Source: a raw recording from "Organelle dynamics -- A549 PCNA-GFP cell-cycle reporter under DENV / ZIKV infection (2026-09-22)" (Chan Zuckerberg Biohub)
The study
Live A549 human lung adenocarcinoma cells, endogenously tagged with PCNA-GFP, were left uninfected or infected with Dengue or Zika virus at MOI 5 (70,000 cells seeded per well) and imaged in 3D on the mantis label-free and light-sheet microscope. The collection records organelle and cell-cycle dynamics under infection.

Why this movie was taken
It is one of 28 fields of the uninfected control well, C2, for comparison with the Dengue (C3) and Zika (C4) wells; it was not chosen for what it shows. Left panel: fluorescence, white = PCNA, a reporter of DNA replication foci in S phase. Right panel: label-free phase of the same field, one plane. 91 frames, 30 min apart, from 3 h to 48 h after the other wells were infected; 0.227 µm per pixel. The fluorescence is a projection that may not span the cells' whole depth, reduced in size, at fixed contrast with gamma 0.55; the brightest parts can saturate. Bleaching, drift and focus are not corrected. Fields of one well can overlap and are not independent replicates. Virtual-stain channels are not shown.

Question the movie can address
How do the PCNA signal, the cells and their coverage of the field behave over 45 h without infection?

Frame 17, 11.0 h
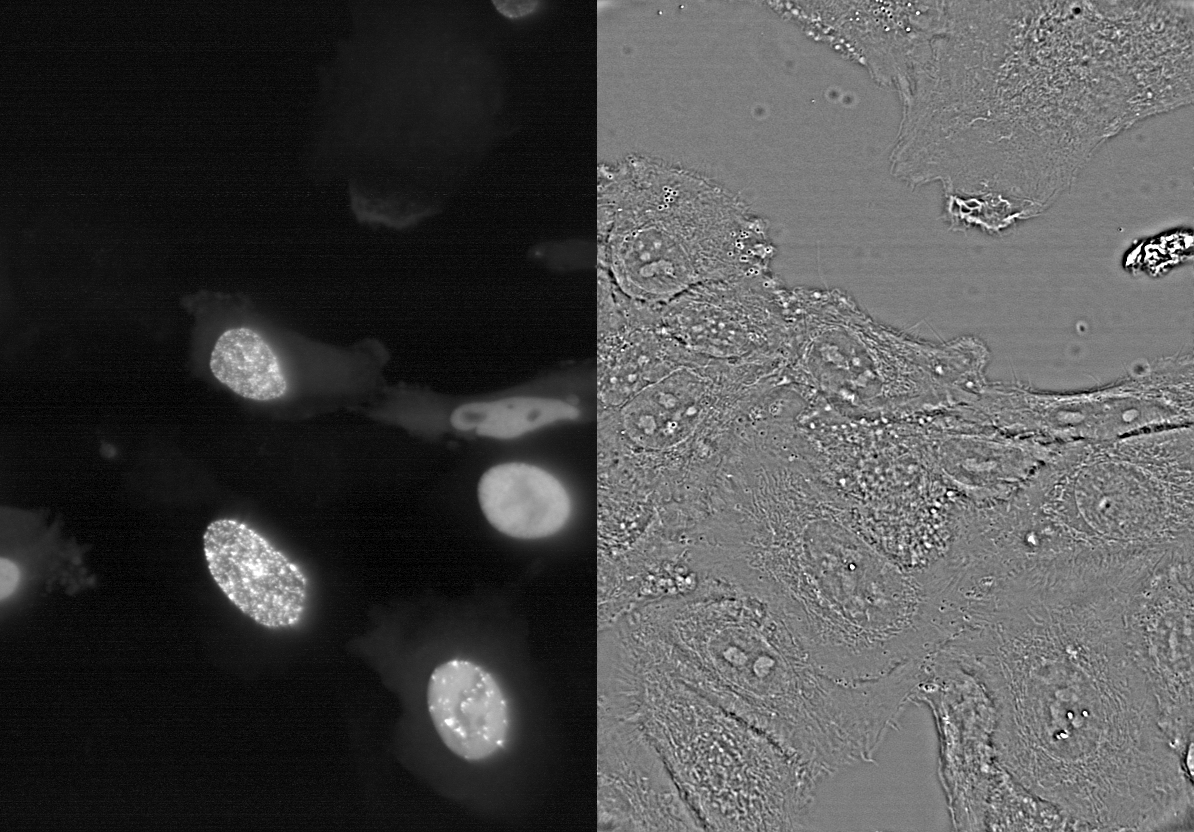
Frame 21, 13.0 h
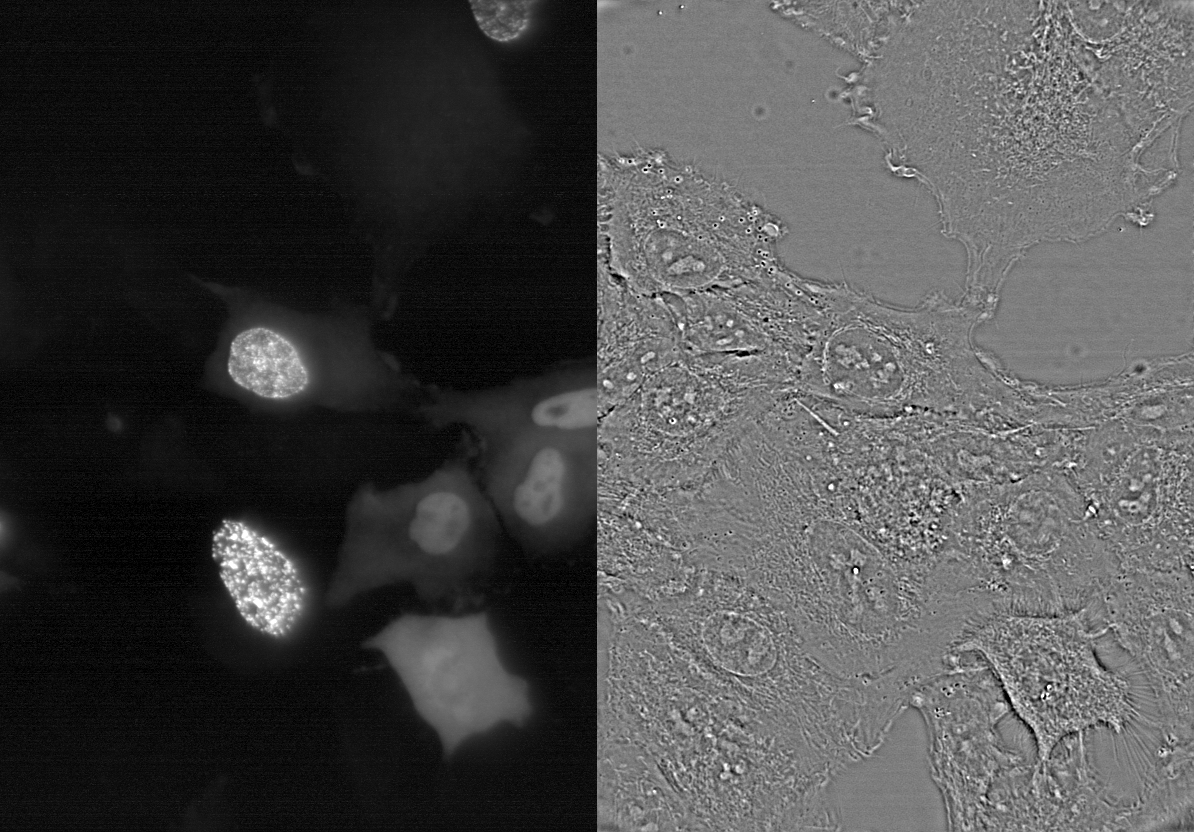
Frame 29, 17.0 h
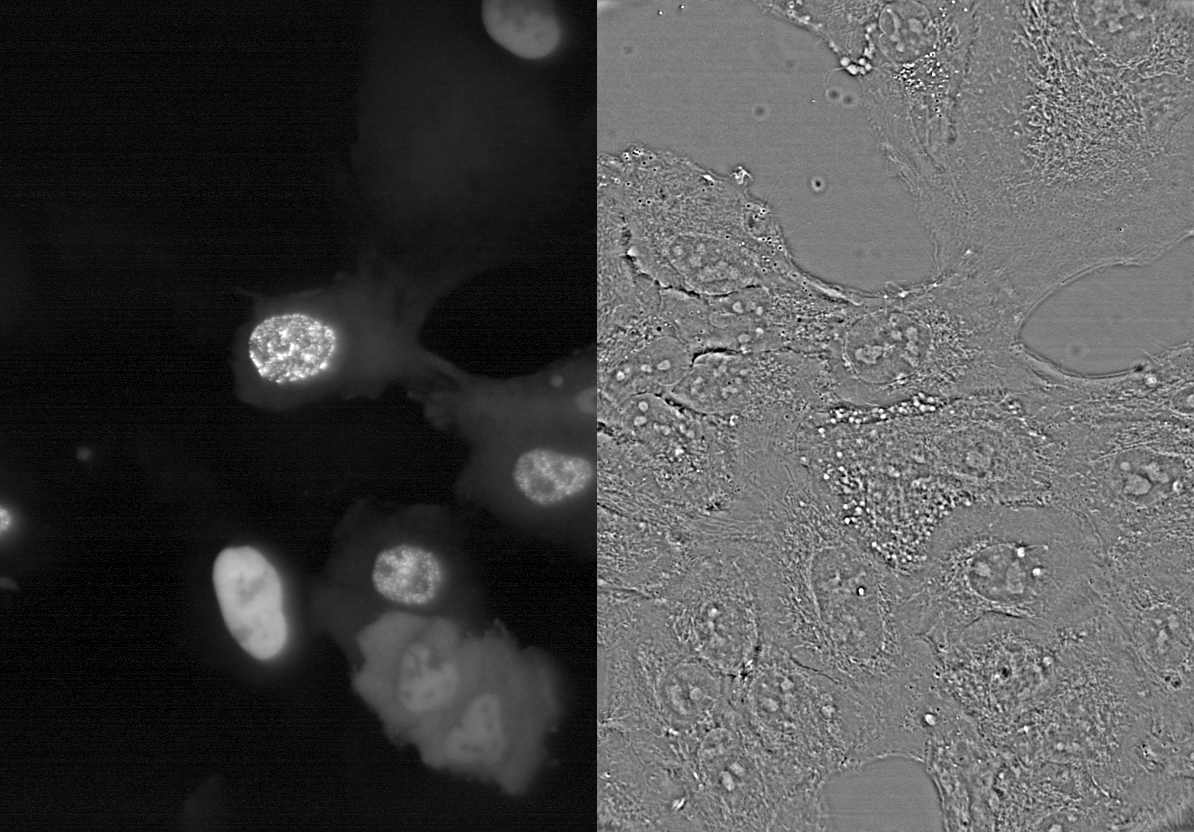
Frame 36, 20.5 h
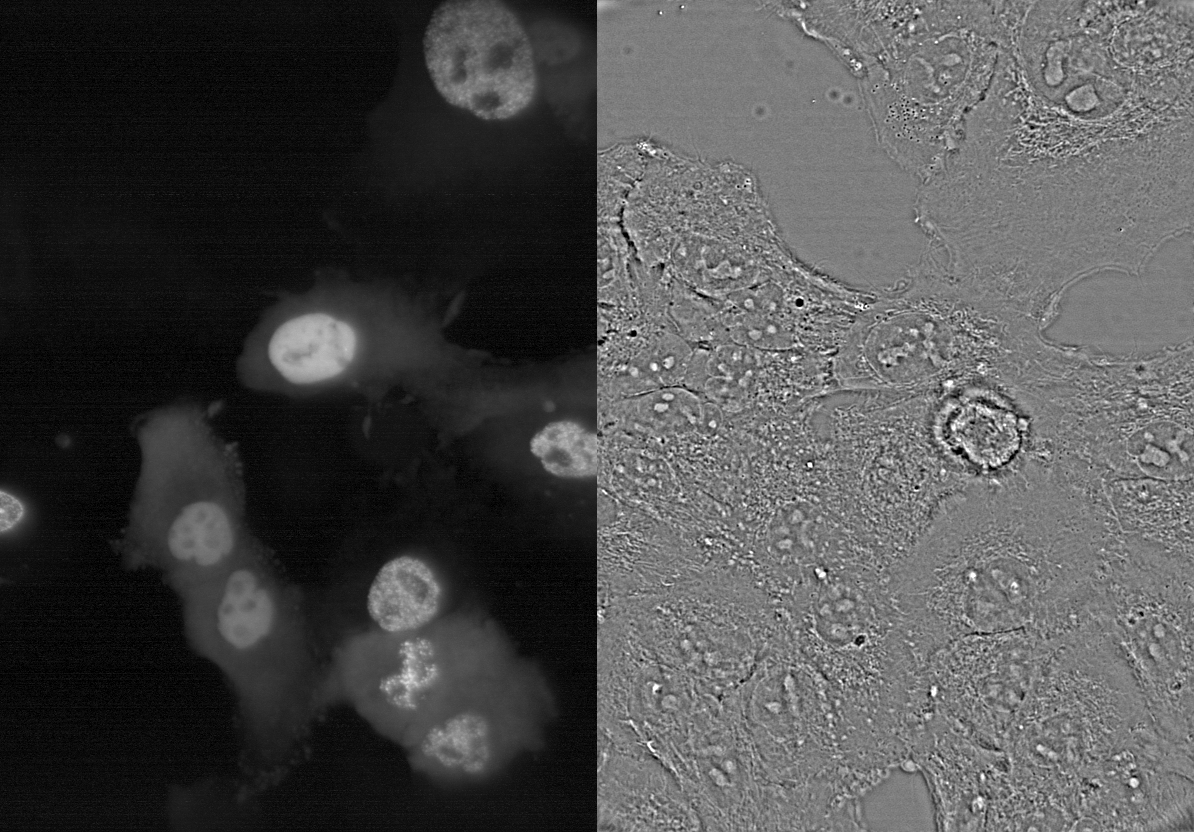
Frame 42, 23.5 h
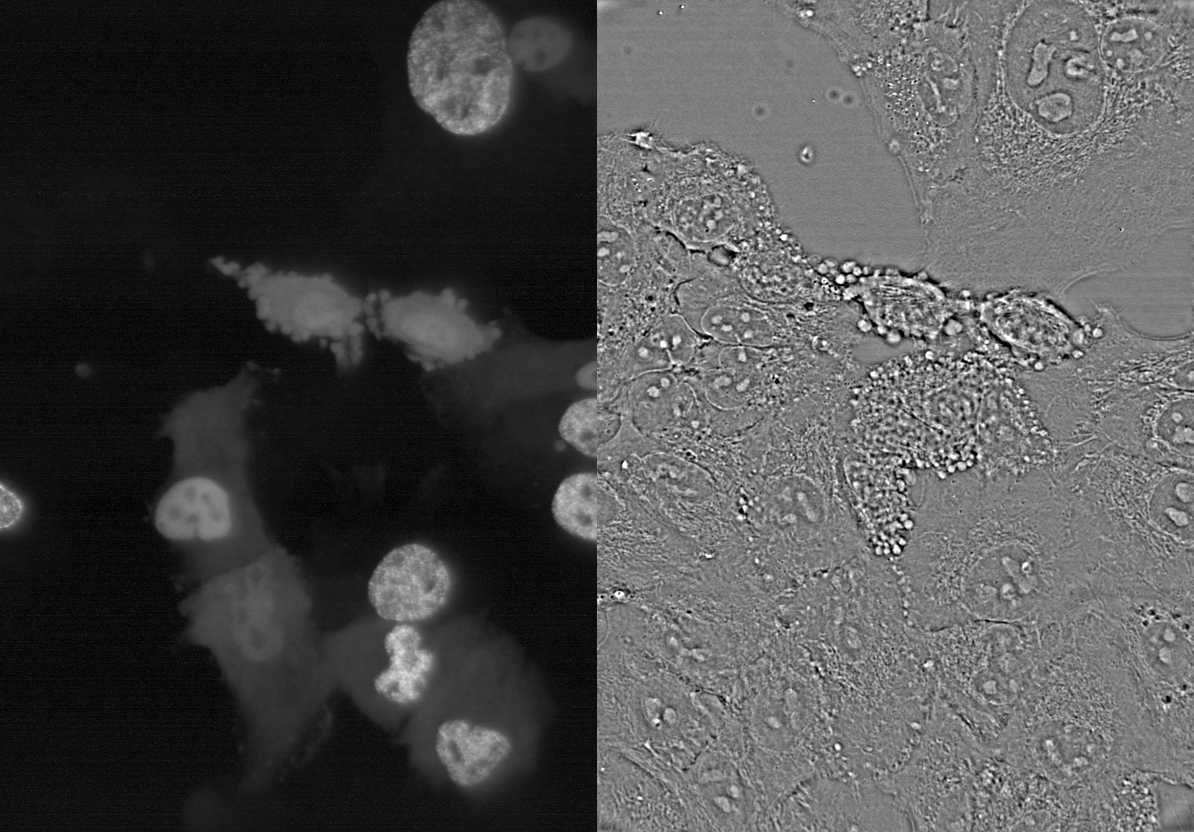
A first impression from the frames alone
Slow nuclear recovery of PCNA and misshapen nuclei recur over two generations in one family. Seen: after the lagging cell divides at 14.0 h, its daughters' nuclei are only slightly brighter than their cytoplasm at 15.5-17.0 h, and one is cross-shaped at 20.5 h. Both daughters' own divisions (36.5 and 39.0 h) again leave nuclei hardly visible over bright cytoplasm until about 41.5 h, and several are bilobed at 44-48 h. The neighbouring family shows clear nuclei within about 0.5-1 h of division at both 12.5-13.0 and 36.0 h. Inference: a heritable difference in post-mitotic envelope assembly, import or chromosome content may run in the family. Shared crowding or thick cytoplasm is the main alternative.

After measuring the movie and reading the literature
Some sister nuclei refill slowly after division
In one uninfected well of cancer cells, some daughter cells take hours instead of about one hour to gather a replication protein back into the nucleus after division, sometimes with lobed or fragmented nuclei; it recurred over two generations in one family but also occurred in others, so inheritance is not shown.

When a human cell divides, its nuclear envelope opens and PCNA floods the cytoplasm; each daughter then rebuilds the envelope and draws PCNA back. The first reader saw one family doing this slowly over two generations, with misshapen nuclei.

Two limits come first. The ratio is read from a projection of unknown type, in which thick cytoplasm over a nucleus lowers it, and no single plane, DNA or envelope marker was available. Cause is therefore untested.

The slow family is there. All 6 of its daughters, from 3 of 3 divisions, had nuclear to cytoplasmic ratios below 2.5 at 1.5-3 h, including the five lowest of 18 daughters; families A and C reached about 4 by 2 h. But 6 of 12 daughters outside the family were also below 2.5, among them one of the two 36 h neighbours called fast. The contrast is one of degree. Shape, judged by eye, is partly separate: the kidney-shaped cell gave two lobed daughters, its sister gave rounder ones, and some slow nuclei elsewhere were smooth.

In other control fields, 0090 has two daughters that became lobed, one measured losing nuclear PCNA (2.7 to 1.5); both divided and their progeny look micronucleated, while nearby pairs stayed round and refilled fast. Field 0061 speaks against inheritance: two fast sisters gave slow progeny in the three daughters measured. Lobed nuclei appear in all four other fields, all from the same well.

Two events were missed. The B mother's ratio fell from 44 to 6 before mitosis, and a C-family cell lost its nuclear PCNA within an hour in interphase and later had blebs, as in nuclear rupture.

My reading, at about one half, is sporadic poor nuclear compartmentalisation after division that can recur. Against it, ratio falls with cytoplasmic brightness (rho -0.86, partly built in), absolute nuclear signal does not (-0.05), and B pairs are brighter per area, as thick cells would be. Projection could thus produce much of the slow ratio, though not the lobes or the abrupt losses. Sister similarity (ICC 0.69, 8 pairs) rests on medians with some off-cell discs and on sisters sharing place and time.

The nearest paper I opened, PMC6051344, shows micronuclei importing poorly and recurring over divisions. What is left as new is modest: slow refilling of whole nuclei in untreated A549 cells, recurring in one family. Single-plane ratios over the archive's tracked lineages, scored blind, would decide.

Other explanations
1. Projection: thick or bright cytoplasm over the nucleus lowers N/C (about 0.25 as main cause). For: N/C falls with cytoplasmic brightness (rho -0.86, n = 18, partly automatic because cytoplasm is the denominator); absolute nuclear signal does not vary with it (rho -0.05); B nuclei are no dimmer than A's (0.21-0.27 against about 0.16-0.23 in the first hours, product of N/C and C); B pairs are brighter per area. Against: lobed shapes and abrupt losses are not made by thickness alone. Not excluded.
2. Crowding, time or cumulative light dose (about 0.15; could also lie upstream of the best explanation). For: many slow pairs come late and sisters share place. Against: A1-L and A2-L beside B were fast at 36-38 h; 0090 has round, fast pairs beside fragmented nuclei. Local density was not measured.
3. Heritable defect of the family (about 0.1). For: B slow in both generations; misshapen 0090 mothers give micronucleated progeny. Against: in 0061 fast sisters (N/C 3.3 and 4.6 at 1.5 h) gave slow progeny (1.63 and 1.43 at 2 h; 1.06 at 1.5 h, 3 daughters measured, links by eye on sparse frames); main-movie C (fast) gave C1 daughters at 1.8-2.4; in 0126 a round mother gave lobed daughters by eye. One of the 0061 sisters was itself lobed although fast.
4. Interphase rupture: counted within the best explanation; fits C-lower and 0090, not the steady B rise.
5. Focus, bleaching, saturation (<0.05): neighbours in the same frames are sharp; saturated pixels at most 0.2% in sampled frames.

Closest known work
Nearest opened: PMC6051344 (passages). RPE-1 p53kd; in 71% of divisions micronuclear chromatids missegregated and stayed as micronuclei in one or both daughters; micronuclei import poorly. Same: import fault with nuclear abnormality recurring over divisions. Differs: micronuclei, DNA labels, not slow refilling of the primary nucleus.
PMC10322708 (opened, passages): variably penetrant heritable transcription defects from micronuclei, tied to defective import. Differs: induced, chromosome-level.
PMC13761373 (opened, only the abstract passage returned): blebs form within 12 h of mitosis and lead to repeated ruptures, NLS-GFP. Close to C-lower; not slow refilling.
Abstract only: PMC6505630, PMC7289584, PMC6039982 (A549 pedigrees under a toxin).
Left as new: hours-long slow refilling of whole primary nuclei in untreated A549, recurring in 3 of 3 divisions of one family, as projection ratios only.

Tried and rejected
- Simple family inheritance: not supported; fast parents gave slow daughters (0061, main C).
- Less PCNA in B: rejected; B pair totals (3020-3580) are as high as or higher than D (3407), C (2546-2596) and A1 (about 1820).
- Sister similarity (ICC 0.69, 8 pairs, permutation p = 0.008): kept only as a hint. It uses medians that include off-cell discs and pools two generations; sisters share place and time, and A1's sisters disagree (5.5 and 1.9).
- Mitotic failure: divisions B, B1 and B2 each gave two daughters, mitosis lasting about 0.5-1.5 h; chromosome errors cannot be scored.
- B mother's leak without loss of total (3388 to 3556): windows were moved and may include neighbours, so conservation is approximate.
- Not done: nuclear solidity per family, blinded scoring, local density, measured G2 ratios of the B1 and B2 mothers, corrected discs. The call budget was spent; single planes are not in this movie.

